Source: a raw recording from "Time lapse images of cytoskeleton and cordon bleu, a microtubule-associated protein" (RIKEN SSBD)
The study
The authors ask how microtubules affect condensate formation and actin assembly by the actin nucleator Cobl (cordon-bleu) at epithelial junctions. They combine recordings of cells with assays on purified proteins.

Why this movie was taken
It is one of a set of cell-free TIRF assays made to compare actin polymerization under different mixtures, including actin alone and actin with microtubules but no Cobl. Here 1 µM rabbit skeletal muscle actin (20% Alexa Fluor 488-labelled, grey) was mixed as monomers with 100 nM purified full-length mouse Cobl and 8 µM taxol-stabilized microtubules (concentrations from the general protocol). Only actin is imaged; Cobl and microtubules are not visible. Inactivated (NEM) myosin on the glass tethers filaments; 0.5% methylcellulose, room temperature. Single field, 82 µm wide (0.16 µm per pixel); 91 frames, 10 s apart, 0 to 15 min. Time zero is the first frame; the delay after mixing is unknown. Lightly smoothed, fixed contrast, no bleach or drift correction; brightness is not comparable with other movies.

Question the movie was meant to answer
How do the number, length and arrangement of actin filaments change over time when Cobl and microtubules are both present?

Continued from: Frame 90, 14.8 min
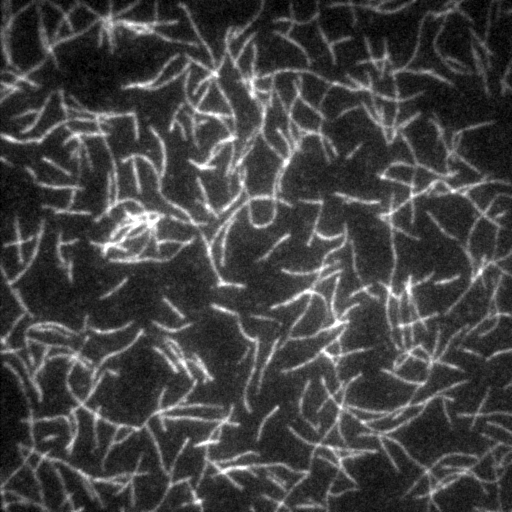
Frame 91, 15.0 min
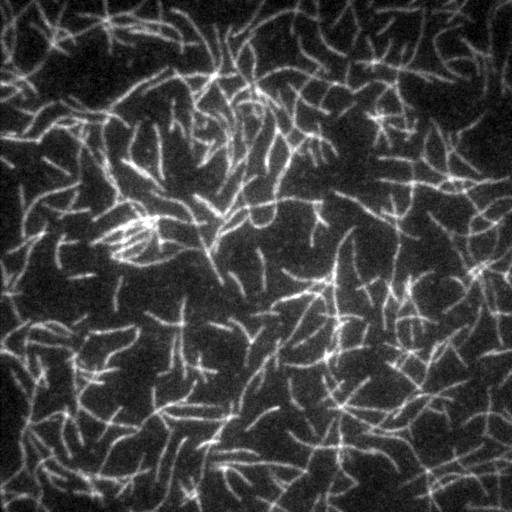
Actin ends the recording as a crowded, still-rearranging network that is still gaining filament. The roughly 25 µm curved strand loses its upper segment, now a separate filament, and the short piece at its lower tip. Its apparent backbone at 14.8 min was therefore several filaments in contact. Conversely, the filament arching across the J's arms joins a short neighbour across a gap of about 1.5 µm, too fast for monomer addition, while the J's bend holds.

The left cluster keeps its core as its oblique filaments spread into a fan. Above it, strands swing up to bridge the actin-poor gap to the upper-centre focus, whose meeting point stays put. The upper-left star holds while its bright arm opens into separate strands.

Overall, filament number rose early and single filaments lengthened only modestly. Total filament length on the glass then kept climbing, from about 1,170 µm at 10 min to about 1,960 µm now, while reversible contacts around held points set the arrangement. NEM-myosin could anchor these, with Cobl or crowding linking filaments; any microtubule contribution needs comparison with mixtures lacking them.

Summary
Actin monomers assemble by slow nucleation, then elongation. NEM-myosin tethers filaments and methylcellulose confines them, so filaments near the glass also meet and stick. Only about four filaments were visible at 0 min, roughly 25 at 2 min, 55 at 4 min and just over 100 at 6 min. Some newcomers arrived already formed, so this rise mixes nucleation with landing. Followed filaments gained only about 0.3 to 0.6 µm per minute.

From about 6 to 8 min, actin joined into V's, chains and asters, which kept loosening and refocusing. Long strands often formed or split within 10 to 20 s, too fast for monomer addition.

Surface actin rose throughout: total filament length was about 160 µm at 4 min, 770 at 8 min, 1,170 at 10 min and 1,960 at 15 min. The gain slowed from roughly 190 to 110 µm per minute but had not stopped. The recording ends with a crowded, loose network that is still rearranging.

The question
Largely answered for this mixture. Filament number rises strongly to about 9 min, and surface actin keeps increasing to 15.0 min, although overlap prevents an exact late count. Typical separate filaments lengthen from about 1 to 3 µm at 2 min to 3 to 6 µm by 8 min, with no clear lengthening after that; longer strands are mostly filaments in contact. Arrangement goes from scattered rods to asters and chains, then a connected, mixed-orientation network with brief local parallel packing. No lasting shared alignment appears.

Other movies of the set give context. At 10 min, surface filament length was about 1,000 and 1,370 µm in the two other Cobl-plus-microtubule replicates, but only about 430 µm in one actin-alone movie and 420 µm in one with microtubules and no Cobl; a second actin-alone movie was sparser still. The Cobl mixture therefore assembles surface actin earlier and in greater amount, as expected of a nucleator, while microtubules alone add nothing obvious. The comparison is rough, because contrast settings differ and mixing delays are unknown, and without a Cobl-only movie it cannot show what microtubules do to Cobl.

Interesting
1. Filament number outpaced elongation. Filaments grew at a third or less of the rate reported for free 1 µM actin (PMC10216264). Cobl is not needed to explain this: tracked filaments in the control movies lengthened no faster, so less active actin, tethering or the medium are likelier. Moderate confidence; trackable filaments are the stationary ones. Test: two-colour TIRF across Cobl doses, with and without microtubules and with weaker tethering.

2. Some junctions stay put while their filaments exchange. The upper-centre aster and right-edge star kept their meeting points for minutes, and the aster's tail, hooked into a J at 12.3 min, kept its bend in place to the end. This suggests local anchors. A fixed cluster also lasts over 3 min in actin alone, so neither Cobl nor microtubules are required. High confidence in the behaviour, low in the cause. Test: label NEM-myosin, Cobl and microtubules, and omit each in turn.

3. The left cluster keeps gathering short filaments and repeatedly packs them side by side (11.3, 12.3, 13.3 min), then reopens them. Weak cross-links that do not fix filament angle could explain this, but methylcellulose above about 0.2% bundles actin without any cross-linker (PMC2443286), and 0.5% was used here. Moderate confidence. Test: vary methylcellulose, and use Cobl fragments that nucleate but cross-link poorly, if available.

